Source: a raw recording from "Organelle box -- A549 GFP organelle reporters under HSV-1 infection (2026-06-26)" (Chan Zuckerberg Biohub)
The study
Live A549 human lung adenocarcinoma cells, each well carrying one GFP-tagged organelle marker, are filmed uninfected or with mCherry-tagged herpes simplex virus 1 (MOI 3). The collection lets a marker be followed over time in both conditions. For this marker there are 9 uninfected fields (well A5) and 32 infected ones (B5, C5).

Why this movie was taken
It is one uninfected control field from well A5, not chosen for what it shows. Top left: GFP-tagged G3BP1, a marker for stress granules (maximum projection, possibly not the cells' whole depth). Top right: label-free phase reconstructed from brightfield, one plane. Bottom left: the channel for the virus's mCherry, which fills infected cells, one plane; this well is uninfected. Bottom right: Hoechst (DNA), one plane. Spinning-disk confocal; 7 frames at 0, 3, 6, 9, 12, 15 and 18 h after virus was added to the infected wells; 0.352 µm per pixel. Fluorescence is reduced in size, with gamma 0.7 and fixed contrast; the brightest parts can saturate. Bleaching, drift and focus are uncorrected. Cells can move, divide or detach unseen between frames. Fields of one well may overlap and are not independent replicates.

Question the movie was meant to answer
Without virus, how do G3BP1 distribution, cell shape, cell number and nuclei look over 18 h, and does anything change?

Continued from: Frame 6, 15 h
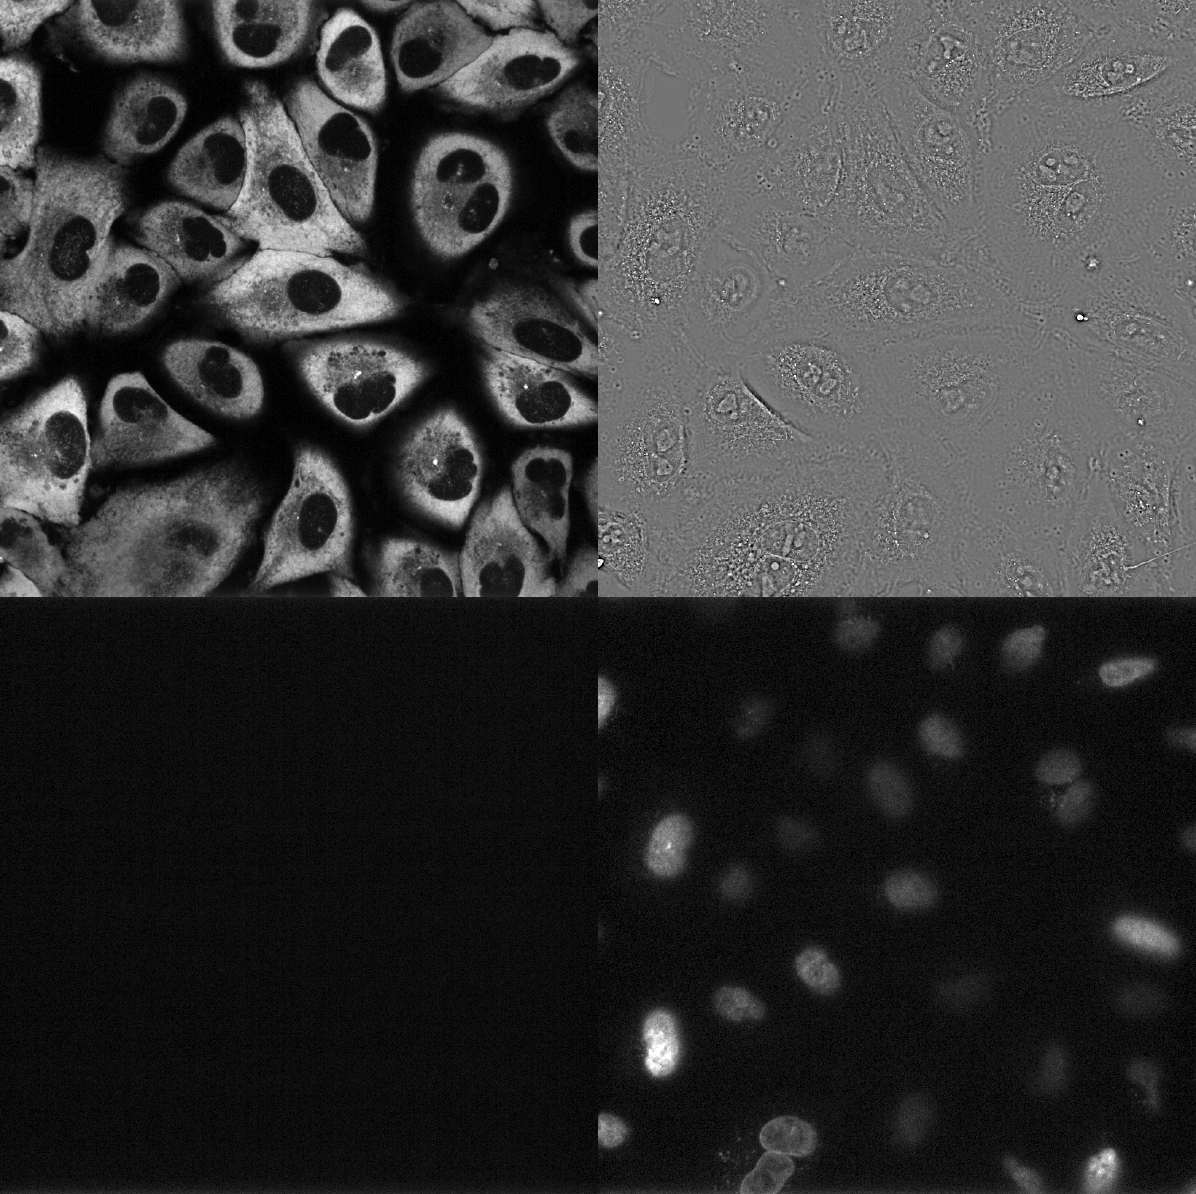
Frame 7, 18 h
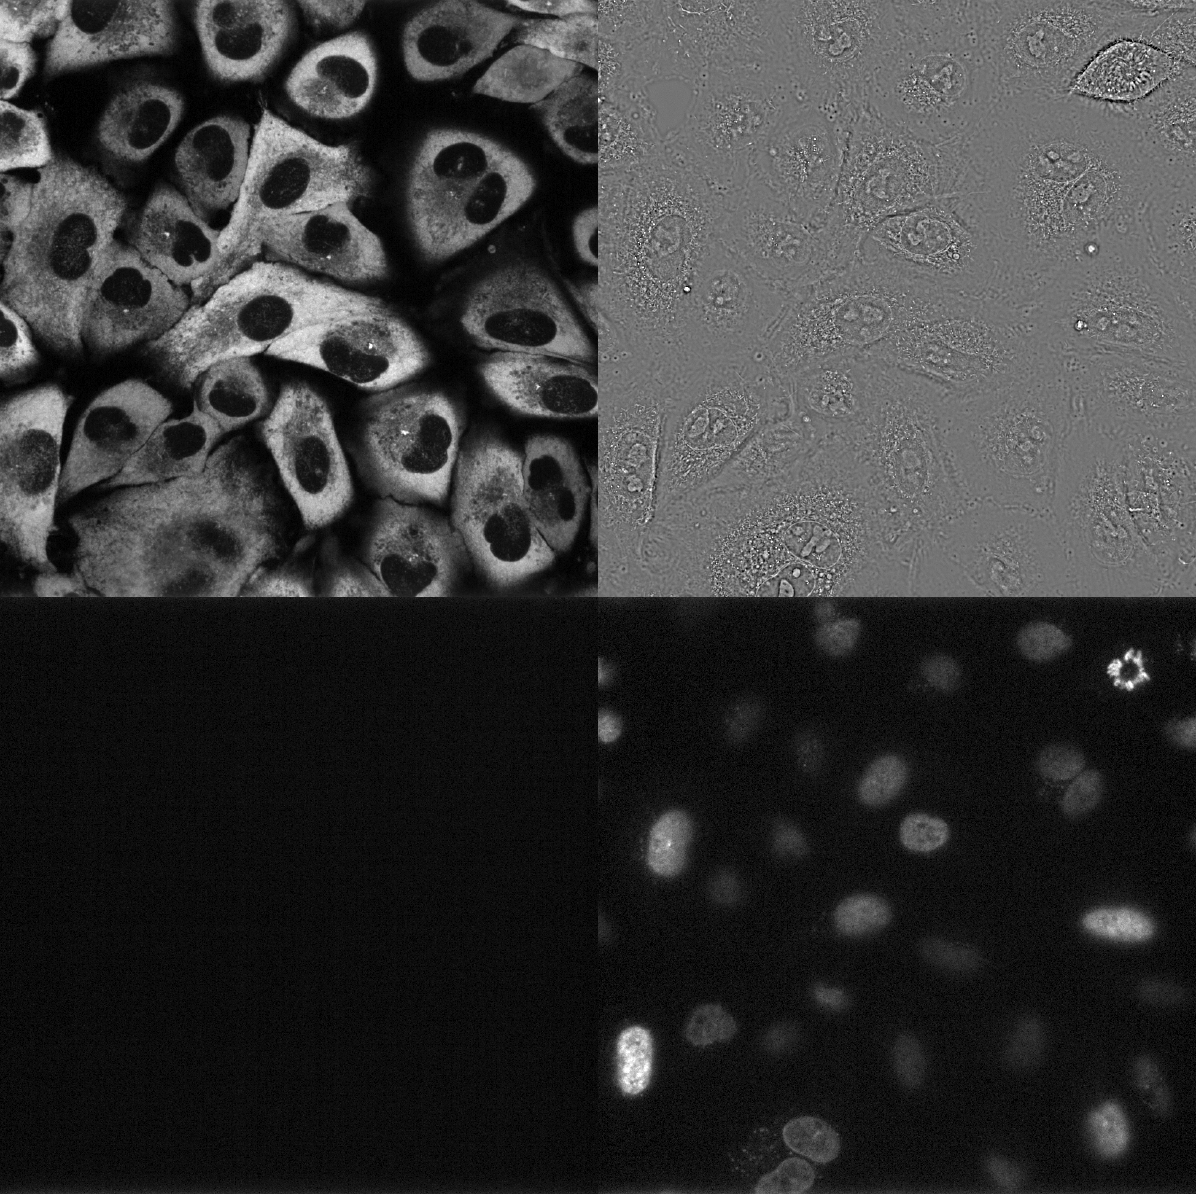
The cells end the 18 h still dividing, with G3BP1 still dissolved. Near the upper right, an interphase cell that already had sharper phase edges than most neighbours at 12 and 15 h has entered mitosis: its chromosomes form a compact ring with an open centre, probably prometaphase chromosomes arranged around the spindle. Envelope breakdown lets G3BP1 mix, so the crisp nuclear shadow is gone; only a faint dimness remains, at about two-thirds to three-quarters of the surrounding cytoplasm's level, probably because the chromosomes still exclude the protein. The stronger phase edges fit mitotic thickening.

Below the long central cell, two smaller cells joined by a narrow neck have replaced one with a lobed nucleus. They are probably daughters still connected or just separating; a small refractile dot beside the neck could be a midbody. Neighbours have slid together, closing gaps among the central cells.

The bright, coarse nucleus at lower left has not entered mitosis, weakening my 15 h suggestion; DNA content, dye uptake or focus are likelier. The upper-right binucleate cell remains undivided.

The perinuclear specks travel with their cells without scattering or becoming widespread. Culture and imaging therefore caused no visible general stress-granule response in this field, although brief granules could be missed between frames. mCherry stays blank.

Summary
In these uninfected A549 cells, translation probably keeps mRNA engaged with ribosomes, so little free RNA is available to condense G3BP1, and the tagged protein stays dissolved in the cytoplasm throughout. Interphase nuclei largely exclude it. In probable mitoses at 3, 6 and 18 h, envelope breakdown lets it mix through the cell; the condensed chromosomes still exclude it at 6 h and partly at 18 h.

The cells keep cycling and crawling. Smaller pairs probably produced by division replace larger cells at 6, 12, 15 and 18 h, and a cell rounded at the right edge at 6 h is replaced by two at 9 h, although the 3 h gaps hide each separation. Nuclei in view, including those cut by the edge, rise from about 20 at 0 h to about 30 at 18 h, through division plus some movement across the field edge.

One left-hand cell loses its bridge to a neighbour by 6 h, contracts between anchored corners, then flattens from 12 h onward. By 18 h cells fill most gaps, and new neighbours press together along narrow contacts.

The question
Without virus, G3BP1 remains diffuse at all seven time points. A few cells carry perinuclear specks from 0 to 18 h; these never become scattered or widespread, so tagged-protein aggregates or lysosomal material seem likelier than stress granules. In an infected field of the same collection, some cells do fill with scattered G3BP1 granules, so such granules would be visible here if they formed and lasted. What changes is the population: cells become more numerous and crowded, repeatedly change shape, and pass through mitosis (clearest at 6 and 18 h). Most interphase nuclei remain intact, though some are lobed or paired. mCherry stays blank.

The movie answers partly. It clearly shows no sustained stress-granule response in this field, but misses brief granules, cannot track every division, and cannot represent the other control fields alone.

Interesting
1. A nuclear cleft that persists. The left-hand cell's nucleus is indented on one side throughout: G3BP1's shadow shows the cleft at 0, 3, 12, 15 and 18 h, and Hoechst outlines a figure-eight at 6–9 h. Hoechst looks smoother by 18 h, probably because the nucleus is less sharply focused. The cleft survives while the cell contracts and respreads, so it does not simply follow cell shape; a lamina fold or a centrosome seated in it are guesses. Fairly sure it persists, unsure what holds it. Test with lamin, actin and centrosome imaging in 3D.

2. A lasting binucleate cell. The upper-right cell has a bilobed nucleus at 0 h, is two separate G3BP1 outlines with a small refractile, possibly midbody-like dot between them at 3 h, then holds two nuclei in one outline from 6 to 18 h without dividing. Failed cytokinesis is plausible, fusion possible. Fairly sure it is binucleate, unsure how it arose. Test with minute-scale membrane and histone imaging, then p53/p21 staining for arrest.

3. Hoechst dots outside nuclei. Fine dots surround the left-hand nucleus (0–12 h) and lie beside the nuclei of the large bottom cell and the binucleate cell (clearest 9–18 h). They could be mitochondrial DNA, dye in lysosomes or mycoplasma. Sure they exist, unsure what they are. Test with mitochondrial and lysosomal markers and mycoplasma PCR.

